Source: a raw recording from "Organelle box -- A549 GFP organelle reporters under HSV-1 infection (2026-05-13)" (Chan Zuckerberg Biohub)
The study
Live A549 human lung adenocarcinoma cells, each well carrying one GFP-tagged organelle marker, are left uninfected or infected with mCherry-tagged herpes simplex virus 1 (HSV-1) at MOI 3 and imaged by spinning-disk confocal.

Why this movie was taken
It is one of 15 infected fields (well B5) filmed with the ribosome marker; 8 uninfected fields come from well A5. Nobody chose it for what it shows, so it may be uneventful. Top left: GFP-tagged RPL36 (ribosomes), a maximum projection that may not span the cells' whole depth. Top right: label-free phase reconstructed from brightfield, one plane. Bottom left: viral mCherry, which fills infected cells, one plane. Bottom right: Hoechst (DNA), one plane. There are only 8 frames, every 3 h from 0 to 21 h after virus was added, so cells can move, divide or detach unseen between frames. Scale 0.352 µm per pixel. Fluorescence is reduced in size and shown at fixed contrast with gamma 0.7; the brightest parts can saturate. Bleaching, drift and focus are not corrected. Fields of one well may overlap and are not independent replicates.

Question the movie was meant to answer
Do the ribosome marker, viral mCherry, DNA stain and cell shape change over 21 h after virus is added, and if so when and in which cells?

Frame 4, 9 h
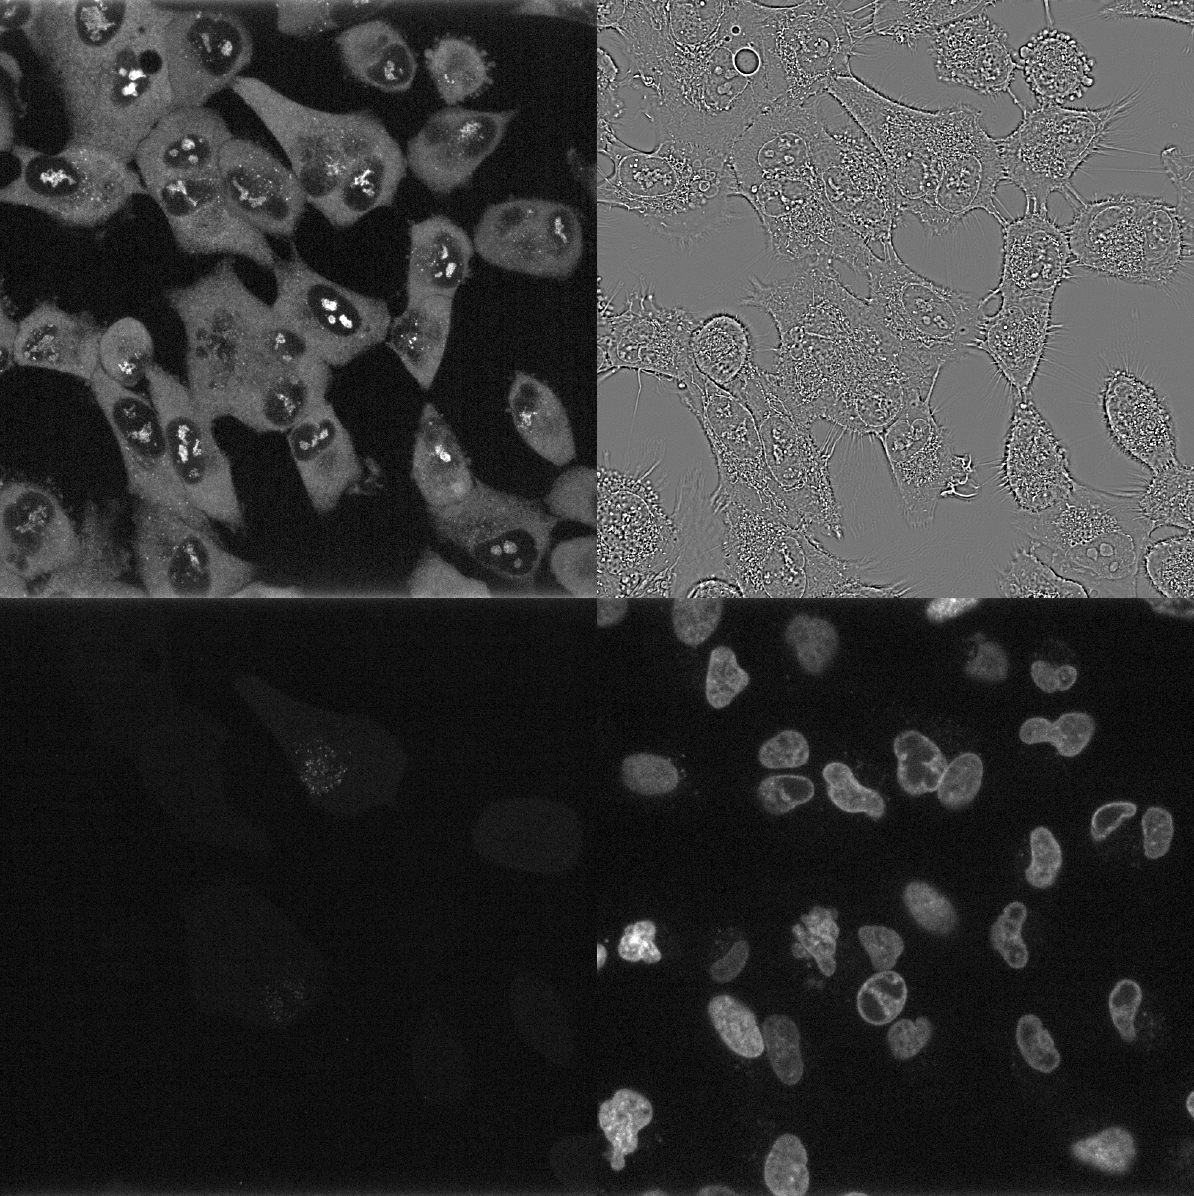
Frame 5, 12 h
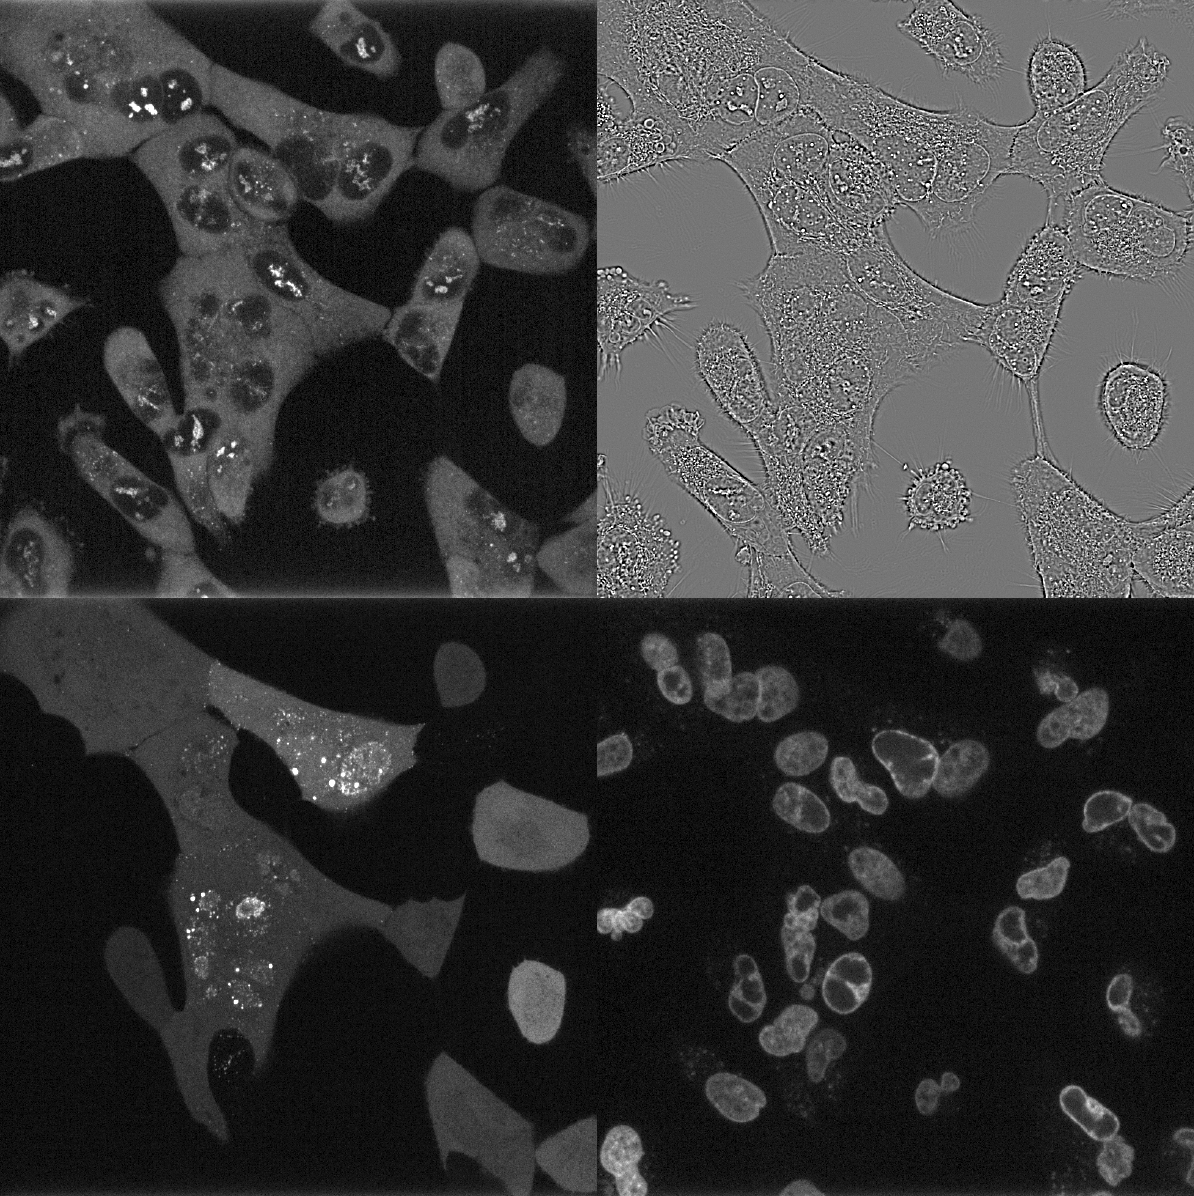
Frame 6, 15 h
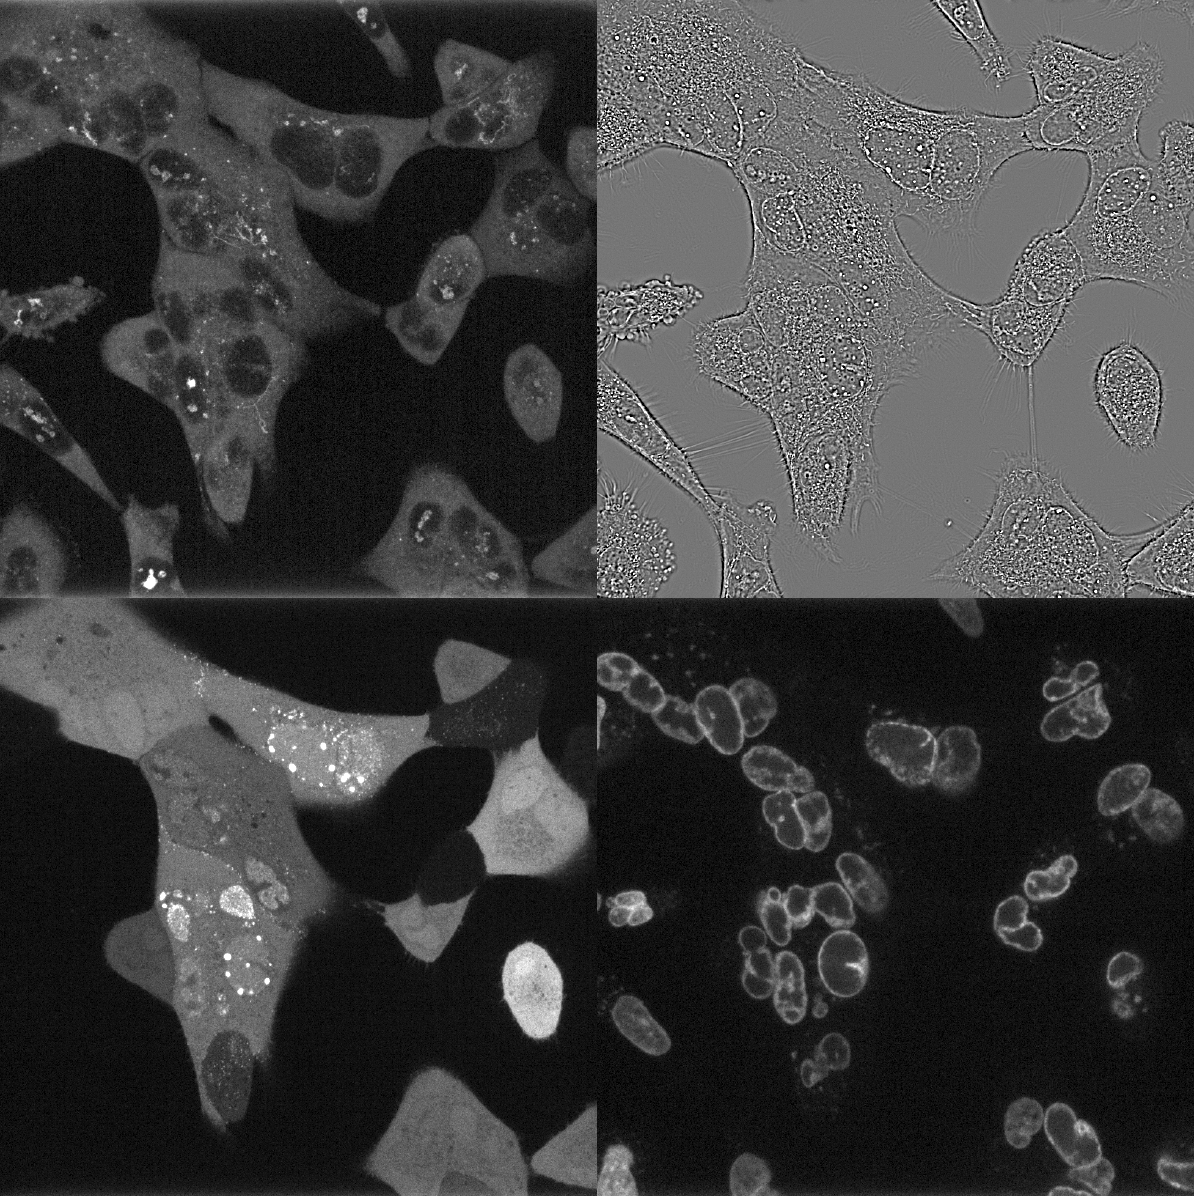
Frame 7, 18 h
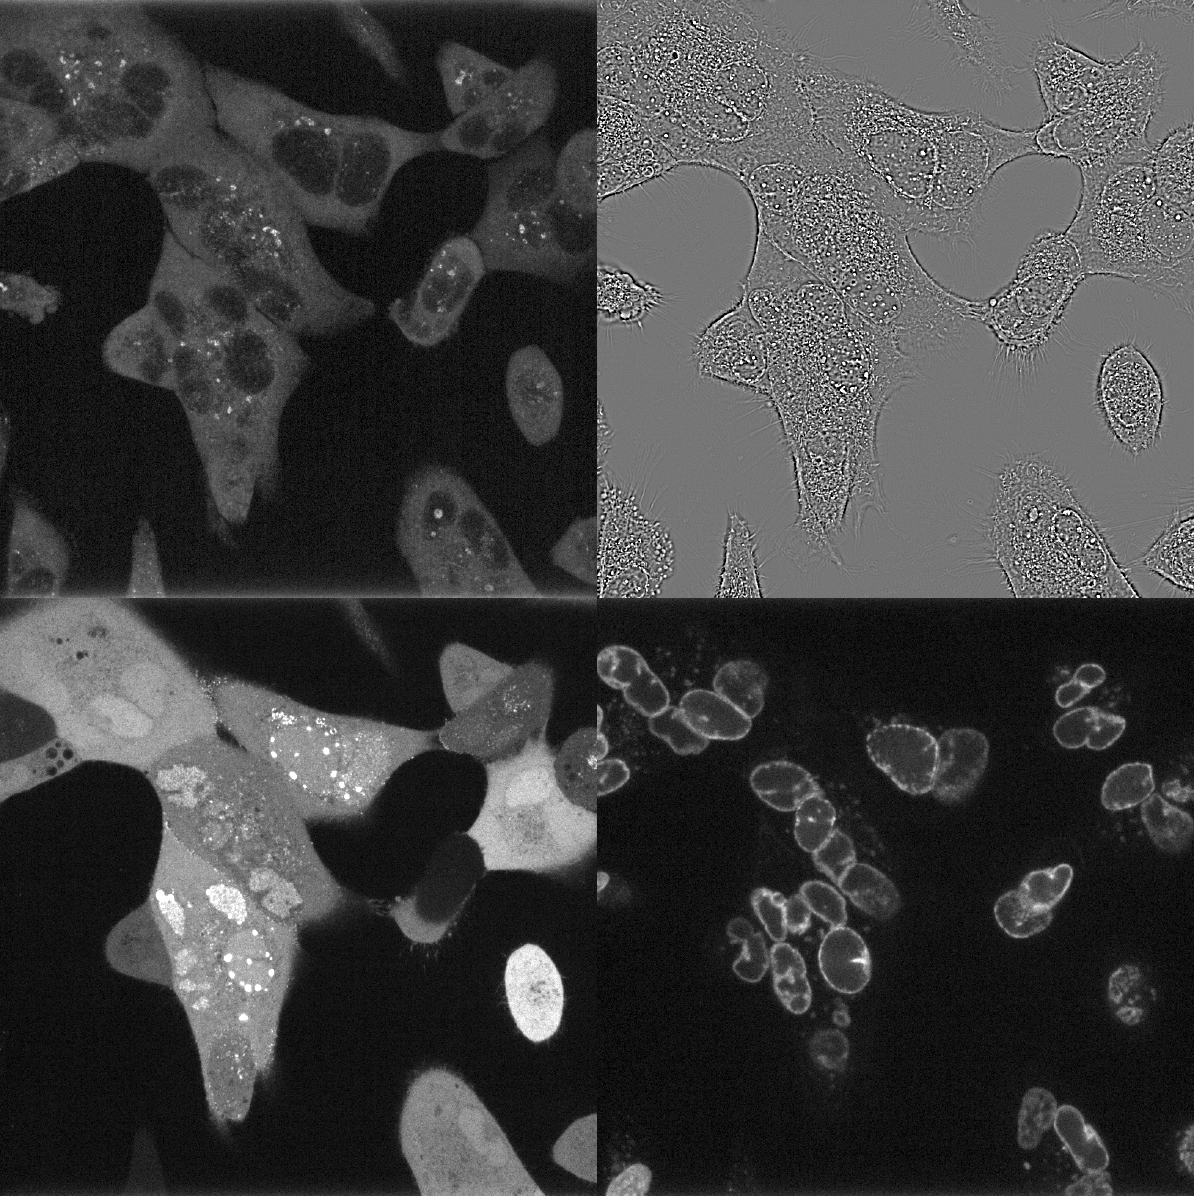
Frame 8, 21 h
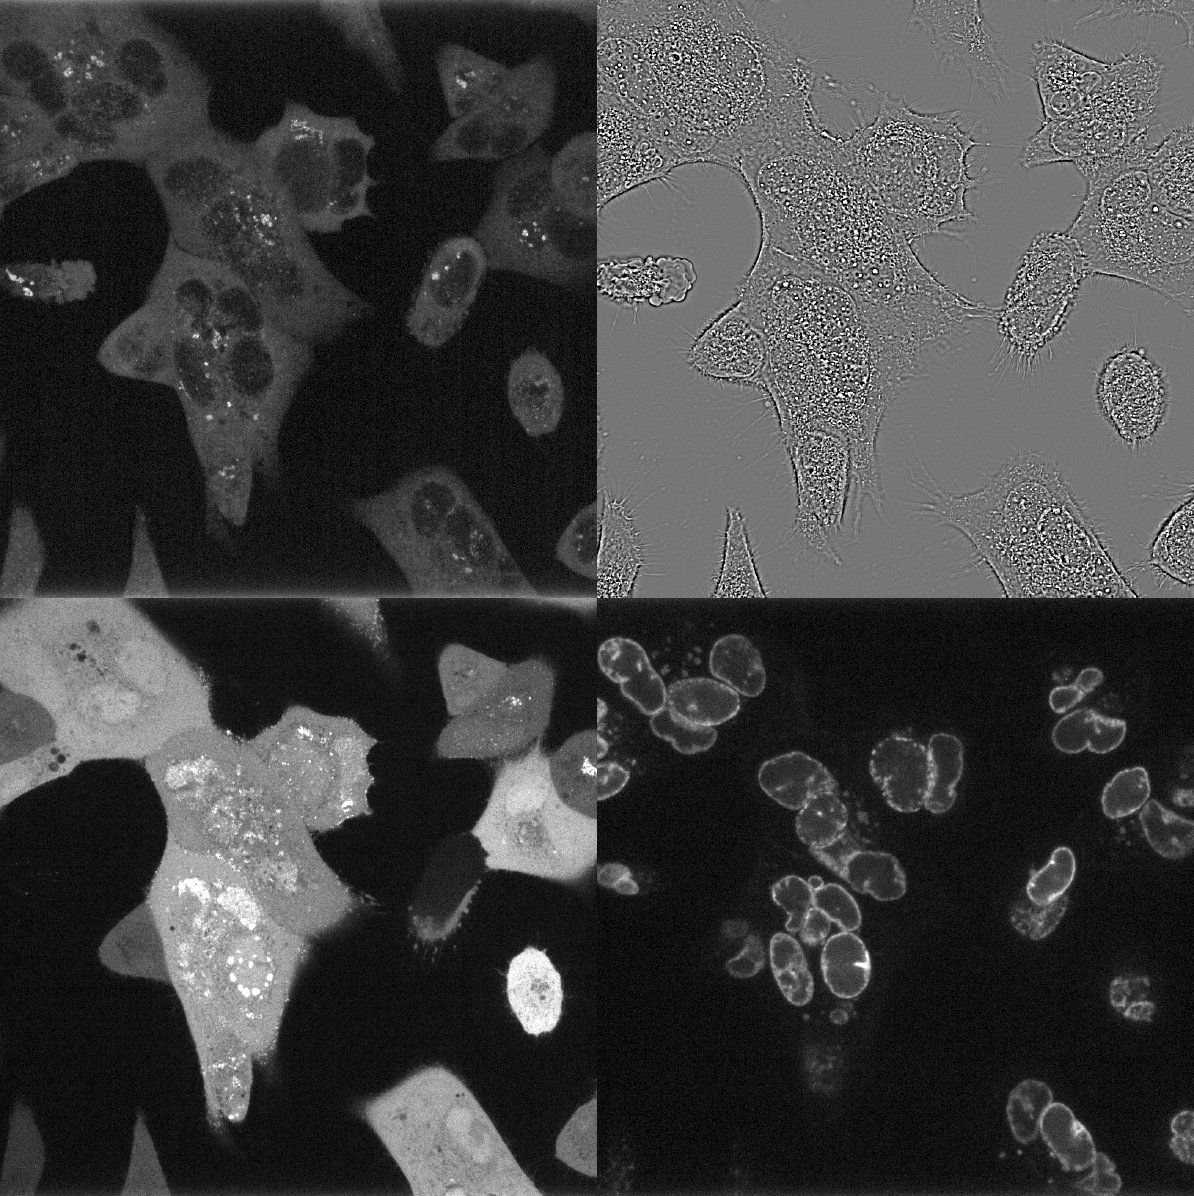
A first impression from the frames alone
Viral mCherry puncta and total mCherry level are uncoupled between cells. Seen: at 9 h the wedge already has puncta over a nucleus while its diffuse mCherry is faint. At 12 h the right-edge cell and the upper-left syncytium have clear diffuse mCherry but few or no puncta, and they stay mostly smooth to 18-21 h, with diffuse nuclear enrichment only. The late upper-right cell at 15-18 h is dim yet has puncta beside its nucleus. So dots are not simply what a cell forms once it has enough reporter. Inference: cells may differ in infection programme, for example productive capsid or tegument assembly versus expression without assembly, or carry viral variants in which mCherry is cleaved or untethered. Single-plane imaging could hide some puncta, but the difference lasts over several frames and involves whole cells.

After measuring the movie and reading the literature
Some herpes-infected cells show dots, others stay smooth
Some herpes-infected cells gather the red viral marker into dots over the nucleus while equally bright cells do not; in five still-dark cells touching dotted cells red dots were already present, which hints at, but does not prove, passage of a labelled form of the virus.

What could not be tested comes first: the construct is unnamed, mCherry is a single plane, and there is no capsid stain, sequence or yield. Cause is therefore inferred.

HSV-1 replicates its DNA and builds capsids in the nucleus, so where a viral red marker collects can say what it is attached to. The first reader saw cells with red dots and equally red cells without. That is real. At 9 h in the main movie, 2 of 7 red regions have dots and 5 do not; two at the same level (17) have 32 and 0. Saturation is absent then and an uninfected field shows no such dots. Across four fields of one well at 15 h, 9 of 48 regions are clearly dotted, 24 have none and 15 are intermediate; brightness does not predict density (rho 0.18, n=64). At 12 h it does (rho 0.65, n=50). 'Uncoupled' holds between particular cells, not as a rule, and the classes grade into each other. Bright implanted dots were recovered 92-100% in the smooth cells named at 12 h, but 44-64% in the brightest two at 15 h, and dim ones mostly not.

The first reader's idea that smooth cells do not assemble is weak in one respect: they do not look stalled. Of five nuclei hollowed as in viral replication, 2 are dotted and 3 are not. Early dots lie over nuclei in 46 of 47 cases, which fits a capsid-like component.

Neighbours add a hint. Five dark cells touching dotted cells contain dots, and 4 of 5 then became dotted; the fifth stayed dim. Dark area near dotted cells held 14.1 dots per 1000 um2 against 1.1 near smooth cells at 12 h. Against this, such area in the main movie at 9 h had none, some cells turned dotted without an identified dotted neighbour, and donors were marked by hand. Debris or vesicles are not excluded.

My reading, about 50%, is a mixture of virion-bound and soluble mCherry viruses. The main rival, about 33%, is one tagged virus that assembles or aggregates in some cells; the graded densities and the 12-h correlation favour it. Nearest print is tagged-VP26 aggregation (PMC3432071), with tag reversion (PMC5977239) and few founding genomes (PMC5138200). New here are only the equal-level split in one culture and the dots in five dark neighbours. Naming the construct, or sequencing plaques of each kind, would settle it.

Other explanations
1. One virus whose tagged protein assembles or aggregates in some cells according to cell state or timing (about 33%). For: tagged VP26 aggregation depends on cell type and progression of infection (PMC3432071); 12-h correlation with level; graded densities; cells that turn dotted late. Against: 2 of 5 hollow nuclei dotted and 3 of 5 not, with 15 spots at level 12 but 0 at level 18; clustering by neighbour.
2. First reader's version, smooth cells non-productive (about 7%). Against: hollow nuclei, DNA margination, syncytia and the highest reporter in smooth cells. A late assembly defect is not excluded; yield was not measured.
3. Lysosomal mCherry or uptake of debris or vesicles (about 6%). For: late clumps overlie GFP and Hoechst specks; the B5_14 recipient stayed dim. Against: 46 of 47 early dots over nuclei.
4. Single plane, masking or bleed-through (about 4%). For: one mCherry plane; dim dots untestable in bright cells; GFP contrast raised at dark-cell dots in the main movie and B5_4 (15 and 21 against field sd 7.6 and 5.9). Against: B5_14 dots 0.7 against sd 6.8; bright GFP nucleoli without mCherry dots in smooth cells; equal-level comparison at 9 h.

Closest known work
Nearest: PMC3432071 (opened, passages): fluorescent VP26 in HSV-1 gives nuclear aggregates depending on tag, cell type and time. Same: nuclear dots. Differs: known single constructs. Left as new: only the equal-level dotted/smooth split in this culture and the dots in 5 dark neighbours.
PMC5977239 (opened, passages): some tagged-capsid viruses revert to non-fluorescent. Differs: smooth cells here stay bright.
PMC4664988 (opened, passages): review; VP26 is the usual capsid tag, incorporation varies, capsid proteins aggregate, mixed-colour virus segregates to single-colour plaques. Differs: no dotted/smooth mixture in the passages read.
PMC5138200 (opened, passages): few HSV-1 genomes initiate expression per cell.
PMC9241892 (opened, passages): incoming mRFP-VP26 capsids visible as puncta. Differs: added inoculum, not neighbours.
PMC7948757 (opened, passages): cells differ in HSV-1 stage; there reporter pattern marks stage.
PMC3116869 (abstract only): VP26-mRFP in nuclei with a cell-filling dTomato, a deliberate two-virus PRV experiment.
PMC5977213 (opened, only the reference list matched): recombination between marked viruses.

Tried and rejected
Automatic 9-h watershed broke into noise, replaced by coarser components. First spike-in run gave no output, rerun (printout cut near the end, summary). First dark-cell rate missed small enclosed dark cells; replaced by a check, which still assigns most upper-right dots to the nearest smooth cell. Dim-dot absence in bright smooth cells was dropped as evidence because implants of that amplitude were mostly not recovered. No P value is claimed for neighbours: five cells, hand-chosen donors, one well. A count of all dark neighbours with and without dots was not made.
Excerpting: mCherry is one plane, so dots above or below it are missed and smooth cells could hold some. Dark cells were outlined on a GFP maximum projection, so a dot could belong to an overlapping cell. Gamma and 8-bit display make linear levels approximate. These could explain single cells, less easily whole multinucleate areas and equal-level neighbours.

